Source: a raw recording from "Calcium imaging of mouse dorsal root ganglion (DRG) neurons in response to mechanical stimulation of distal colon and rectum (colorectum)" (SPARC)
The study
The authors image whole DRGs (T12 to S1) ex vivo, still connected to the colorectum, to characterise responses of colorectal afferents to mechanical stimuli (distension, mucosal shear) and chemical stimuli, and to map where those neurons lie.

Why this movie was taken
It is one of many recordings, not chosen for its content. It shows the L6 ganglion of a male mouse (18.1 weeks, zymosan group). The file name indicates mucosal shear, fluid flow along the colorectal lining; onset times are not recorded. VGLUT2 neurons express the calcium sensor GCaMP6f (brighter when calcium rises); widefield. Only a small share of the neurons serve the colon. Top: fluorescence, reduced in size. Bottom: the same field aligned, each spot's rise over its baseline relative to its surroundings (black none, white 4%), lightly smoothed. The bottom panel hides field-wide changes; focus shifts, movement or debris can light it up, and rings or crescents during shifts are probably dust. 175 frames, labelled 0 to 34.8 s, one kept in 12, so brief events can be missed. The record's frame rate and pixel size do not fit this file; scale unknown.

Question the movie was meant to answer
Do any neurons in this ganglion change their calcium signal during mucosal shear, and if so which and when?

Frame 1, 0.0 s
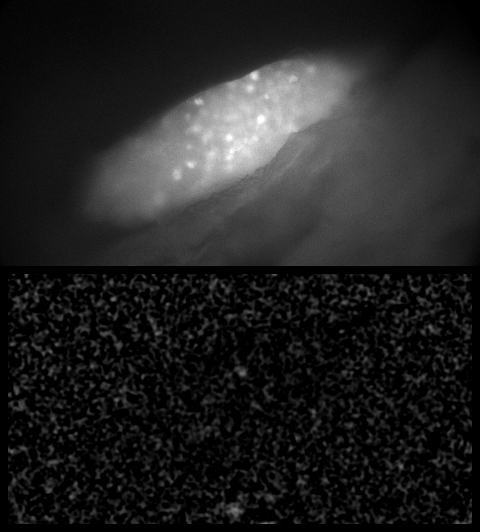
The L6 dorsal root ganglion holds the cell bodies of sensory neurons whose single axon splits, one branch running out to peripheral targets and the other into the spinal cord. A minority of these neurons end in the colorectum. When fluid shears the mucosa, force on those endings, directly or through signals from the epithelium, can open channels and trigger action potentials. Spikes that reach the soma open voltage-gated calcium channels there, and GCaMP6f in the VGLUT2 neurons brightens; it typically rises within tens to hundreds of milliseconds and decays more slowly, so a soma's flash reports firing that began far away in the gut. In this zymosan-group animal, afferent excitability may be altered, but one recording cannot show that.

The ganglion now appears quiet. Some two dozen round somata stand out within the capsule over a diffuse glow from deeper, out-of-focus neurons and axons. Their steady brightness may reflect more GCaMP6f, higher resting calcium or a shallower position, so it does not identify active cells. The rise-over-baseline map is mostly fine noise across ganglion and surroundings alike; a faint patch inside the ganglion is too weak to call a response, and a similar one lies outside it. Whether shear has begun is unknown.

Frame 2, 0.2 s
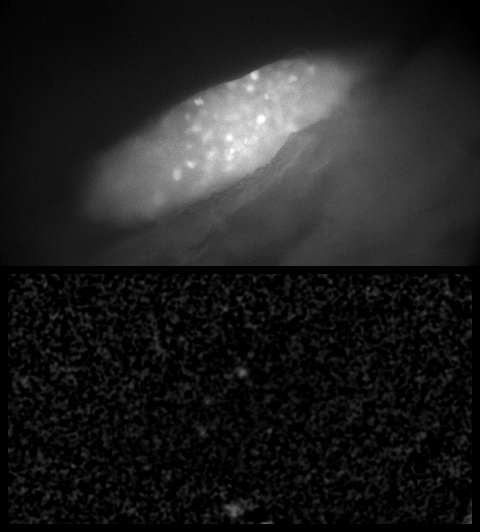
The ganglion stays essentially quiet: no soma brightens abruptly, as a neuron would if a volley of spikes from the gut had just reached it. The faint patch inside the ganglion is still there in the same place and stands out a little better, mainly because the surrounding noise has fallen. Its persistence makes pure noise less likely than I first suggested. It could be a neuron whose calcium was already slightly raised when recording began, perhaps one lying out of focus, since no sharply outlined soma sits there. GCaMP6f signals often outlast 0.2 s, so a residue of earlier firing would look much like this.

However, the patch in the tissue outside the ganglion persists just as well, and dust or a small focus offset could produce both. Fainter spots elsewhere in the ganglion barely exceed the noise. A decay in the inner patch alone would favour calcium; so far, nothing can be tied to shear.

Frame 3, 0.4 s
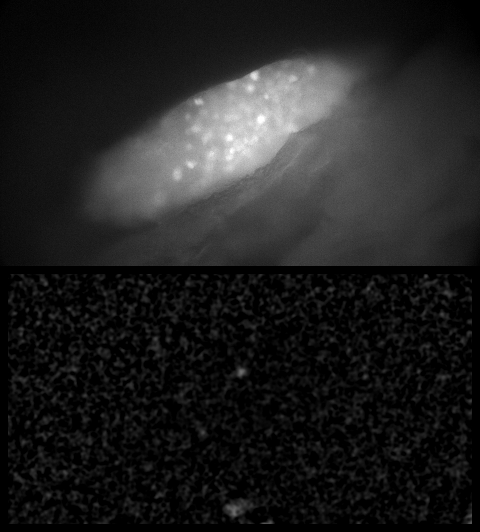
The ganglion's neurons remain quiet: no soma brightens, so there is no sign of a new volley of spikes arriving from the gut. The inner patch neither grows nor clearly decays, which is compatible with a neuron holding slightly raised calcium, since GCaMP6f falls slowly and 0.2 s is short for judging decay. The patch outside the ganglion is just as steady, however, so a fixed optical offset explains both equally well.

Of the fainter spots within the ganglion, one stays in place toward its lower edge, while another, between it and the inner patch, has sunk into the noise. The first may be a weakly active or deeper neuron, but it is barely above the background; the second was probably just flicker. The shear-sensitive endings, if this ganglion supplies any, are either not yet stimulated or not firing enough to show at their somata.

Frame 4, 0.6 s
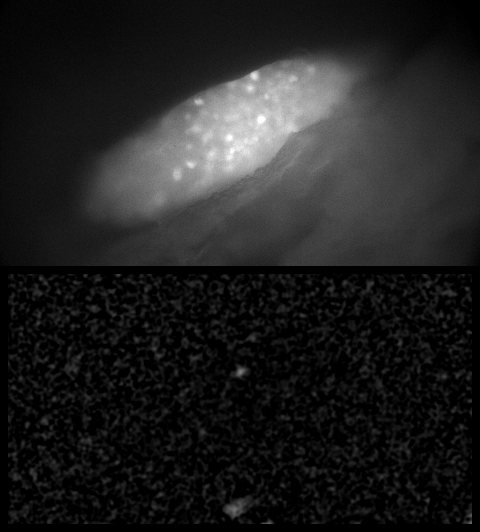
The ganglion's neurons still show no new calcium rise, so no detectable volley from the gut has reached their somata. The inner patch has not decayed over 0.6 s; if anything it is slightly stronger and more drawn out. A neuron left with calcium from one earlier burst should be starting to dim by now, so simple residue becomes a little less likely, although sustained low-rate firing could hold calcium up.

The patch in the tissue outside the ganglion has become drawn out along a similar slant. Two unrelated sites changing alike suggests a slight shift of tissue or focus rather than neuronal firing, but the change is small. The spot toward the ganglion's lower edge is faint but still in place, with hardly any loss since 0.2 s, so it is not mere flicker. A weakly active or deeper neuron would look like this, and so would a small optical offset like the one that may underlie the two brighter patches. Nothing yet points to a shear response.

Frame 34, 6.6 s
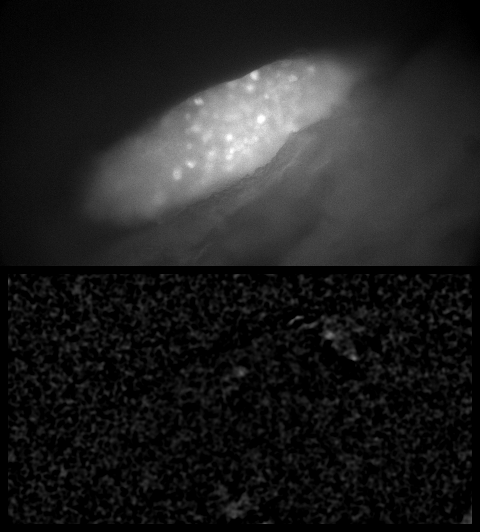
The ganglion lay almost still for its first 5 s, then at about 5.4 s began to rock abruptly, and its neurons show no calcium response as it does so. In the sampled frames a stroke comes roughly every 0.6 s, the largest, near 6.2 s, carrying the ganglion about half a soma's width. Something connected to the tissue has probably been switched on. In this ex vivo preparation, with no heartbeat or breathing, pulses of the shear flow transmitted through the attached gut and nerve are the likeliest driver. In a recording of this same ganglion during probable distension, it also begins to shift near 5 s, in steps of about 5 s. The rocking is therefore a plausible marker of shear, though not proof of it.

A new signal covers the ganglion's tapering end, with thin curved lines along the adjacent capsule. It starts with the strokes, then weakens and returns within a fraction of a second, as tilting or refocusing tissue would, whereas calcium would fill a soma and decay smoothly.

The inner patch has dimmed only slightly since 0.6 s. The patch outside the ganglion held until the strokes began, then weakened and wavered, so motion probably explains that loss. The bright somata keep their relative brightness, which argues against strong firing among them.

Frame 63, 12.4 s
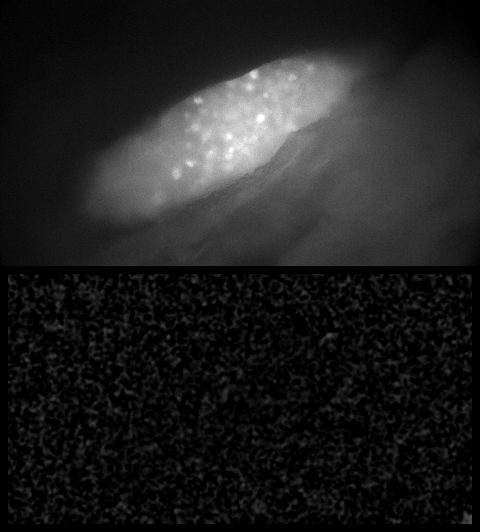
The ganglion's neurons are still quiet: none brightens abruptly while the ganglion goes on rocking. If the strokes come from shear flow, about 7 s of it has so far evoked no detectable somatic calcium rise.

The strokes vary in size and are mostly smaller than at 6.2 s. The broad patch at the tapering end and the capsule lines have faded, but the small spot there revives as a faint, bent streak around 10 s and again near 12 s, when the strokes are larger. A signal that follows mechanical strokes and changes outline suits a tilting tissue edge better than a deep neuron.

The patch outside the ganglion collapsed within about half a second of 6.6 s and has stayed weak, which is too sudden and too close to the motion for a slow drift. The inner patch behaves differently: it has dimmed gradually, by roughly a third since the start, and is faint but not gone. The two therefore need not share a cause. A neuron whose resting calcium is falling could dim this way, but so could a slow change in tilt or focus. Because the patch was there before the rocking began, it is not a response to it.

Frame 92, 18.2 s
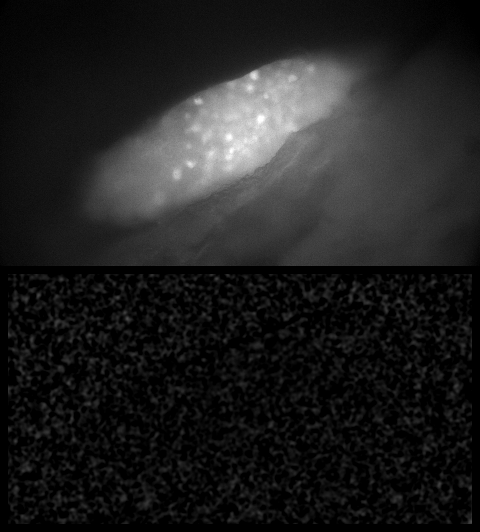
The ganglion's neurons remain quiet through a second bout of stronger rocking. Strokes grew again around 14 to 15.5 s, to roughly a quarter of a soma's width, and have since become much smaller. No soma brightened with them, and the bright cells keep their relative brightness. The apparent strength of each stroke partly depends on which moments were sampled.

The bent streak at the tapering end reappeared during the strong strokes and vanished once they shrank after 16 s. A deep neuron could be driven by the same stimulus, but a streak that comes and goes with the movement is better explained by a tissue edge tilting in and out of its baseline position. The inner patch inside the ganglion continues its slow fade and is now barely above the noise.

A soma with a rise of about 3%, the size counted as a response in similar work (PMC6513768), should usually stand out here, so its absence argues against vigorous firing among the visible neurons. Very brief transients between sampled frames, or weak firing in deep cells lost in the glow, would escape. If the rocking marks shear flow, shear is still under way but weaker or more smoothly transmitted.

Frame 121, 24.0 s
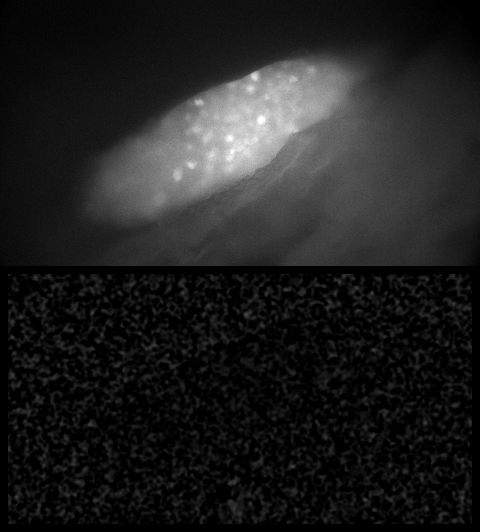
The ganglion's neurons stay quiet, and no soma has gained calcium that stands out from the noise since 18.2 s. The bright cells keep their relative brightness. The ganglion still shifts, but the strokes have shrunk to a small fraction of those at 6 to 8 s, so whatever drives them now moves it much less, or is caught at a different point of its cycle. No volley from the gut accompanies the change.

The clearest change that lasts across neighbouring frames is a very faint patch in the adjoining tissue, well outside the capsule. No neuronal somata are visible there, so a small change in tissue position or focus is the likelier cause. An even weaker smudge near the ganglion's tapering end, close to its edge, does not hold steady and outlines no cell. The inner patch has now sunk to the noise.

If the rocking reflects shear flow, as its abrupt start suggests, the visible L6 neurons may not supply the sheared mucosa, or may fire too little to raise somatic calcium detectably. If it does not, this is simply resting behaviour.

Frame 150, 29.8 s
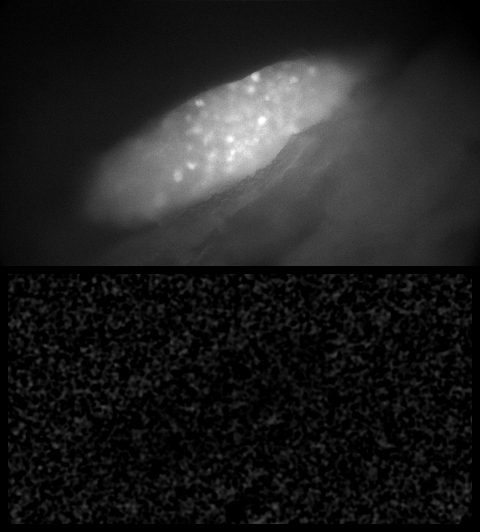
The ganglion stops rocking: small, regular strokes continue to about 27.0 s and then cease, leaving only a slow drift, and its neurons remain quiet throughout. If the strokes were pulses of shear flow, the flow has probably ended after roughly 22 s. No soma shows a calcium rise while they last or when they stop, and the bright cells keep their relative brightness. The weak smudge near the tapering end is no longer distinguishable, which fits its being flicker rather than a firing neuron.

Two faint spots have risen gradually in the middle of the ganglion, clearest from about 26 s. Weak spots have risen in the adjoining tissue as well, where no somata are visible. Spots emerging together in both places, without an abrupt onset, point to slow drift of the tissue beneath fixed marks in the optics rather than to neurons starting to fire.

In the adjoining tissue, the faint patch from 24.0 s has given way to a dark spot with a weak bright strip beside it. Calcium in a fixed soma would brighten and fade in place, so this again suggests movement. Brief bursts between sampled frames, or weak firing in deeper cells, could still have been missed.

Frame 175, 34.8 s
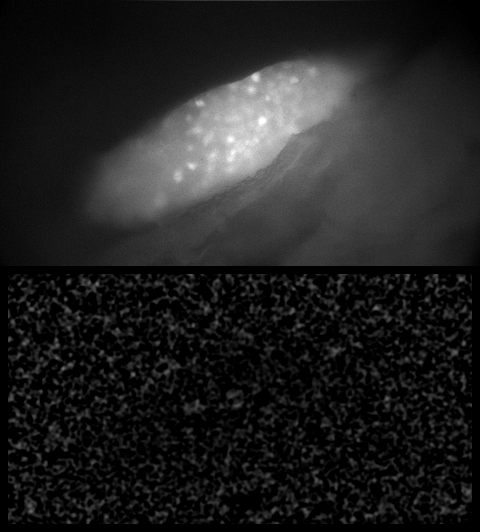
The ganglion's neurons end the recording without a convincing calcium response, and the ganglion itself now only drifts slowly, its rhythmic rocking over. From about 30.4 to 32.6 s, bright specks sweep across the tapering end and past the neighbouring capsule, changing position by several soma widths between frames. Somata cannot move, and the specks pass through the fluid outside the ganglion too, so they are drifting debris. No cell stays bright behind them.

The two faint spots in the middle of the ganglion persist and look partly ring-shaped. Cytoplasmic GCaMP6f can outline a neuron this way because the nucleus stays darker. However, each pairs a dark area with a bright crescent, and neither lines up clearly with a bright soma. A similar group of blobs lights up in nearly the same places when this same ganglion is displaced during probable distension. They are therefore almost certainly marks on the optics revealed by drift. The noise also rises across the whole field in the last frame, so a weak signal there counts for little.

In the frames examined, no neuron shows a clear response to shear. The sampled L6 cells may not supply the sheared mucosa or may fire too weakly to detect, or the stimulus may fall outside this recording. Brief bursts between frames remain possible.

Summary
The L6 ganglion holds the cell bodies of sensory neurons, a minority of which end in the colorectum. If shear excites those endings, spikes reach the soma, open calcium channels and brighten GCaMP6f. No soma showed such a rise in any sampled frame, and the bright neurons kept their relative brightness throughout.

The clearest event is mechanical. The ganglion lay still for about 5 s, began to rock abruptly at 5.4 s, moved by up to half a soma's width near 6.2 s, weakened, and stopped at about 27.0 s. Signals at its tapering end and along the capsule came with this movement. A patch inside the ganglion, present from the start, dimmed slowly and reached the noise by roughly 20 to 24 s. Two faint central spots rose gradually, clearest from about 26 s. Debris drifted past between about 30.4 and 32.6 s.

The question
No neuron can be named as responding to shear. The stimulus time is not recorded, but the rocking probably marks it: in a recording of this same ganglion during probable distension, the ganglion shifts in four steps of about 5 s, the first also near 5 s, matching the 5 s pressure steps used in similar work (PMC6513768). Taking 5.4 to 27.0 s as the likely shear period, no visible soma brightened abruptly at its start, during it or at its end. A rise of about 3%, the size counted as a response in that work, should have been detectable in most visible somata if it lasted several tenths of a second. A T13 ganglion recorded in another mouse during mucosal shear shows several somata with clear rises, so this kind of recording can reveal them.

The negative result is limited. L6 held 90.8% of the lumbosacral colorectal afferents in that earlier study, and nearly half of its L6 colorectal afferents responded to shear, so a response was plausible here. But colorectal neurons are under a tenth of the L6 population, and those supplying the sheared mucosa may lie out of focus. Single spikes between sampled frames and weak or deep responses could be missed.

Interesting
1. The inner patch is about the size of a soma and moves with the tissue during the strokes, so it is not a mark on the optics. It dims almost steadily by about 2.5% over some 25 s, too slowly for a brief GCaMP6f transient. A dim or deep neuron whose resting calcium falls is possible, but slow change in tilt or focus is likelier, because another faint spot toward the lower edge fades over the same period. Confidence is low. Refocusing, or blocking sodium channels with tetrodotoxin plus a Nav1.8 blocker, would test this. It precedes the rocking, so it is not a shear response.

2. The weak central spots are almost certainly not neurons. They match the places where blobs appear when this ganglion is displaced during probable distension, and they rise together with spots outside the ganglion. Moving the tissue deliberately, without any stimulus, should reproduce them.

3. The rocking is certain; its source is not. Pulses of the shear pump transmitted through the gut and nerve are the best guess, given the abrupt start and stop. Colonic contraction is less likely if the bath contained nifedipine, as in the closely similar published preparation (PMC6513768). Logging the pump, varying its rate, and recording with the nerve slackened would settle this. The 0.6 s spacing is only what the sampled frames show; the true rhythm could be faster.

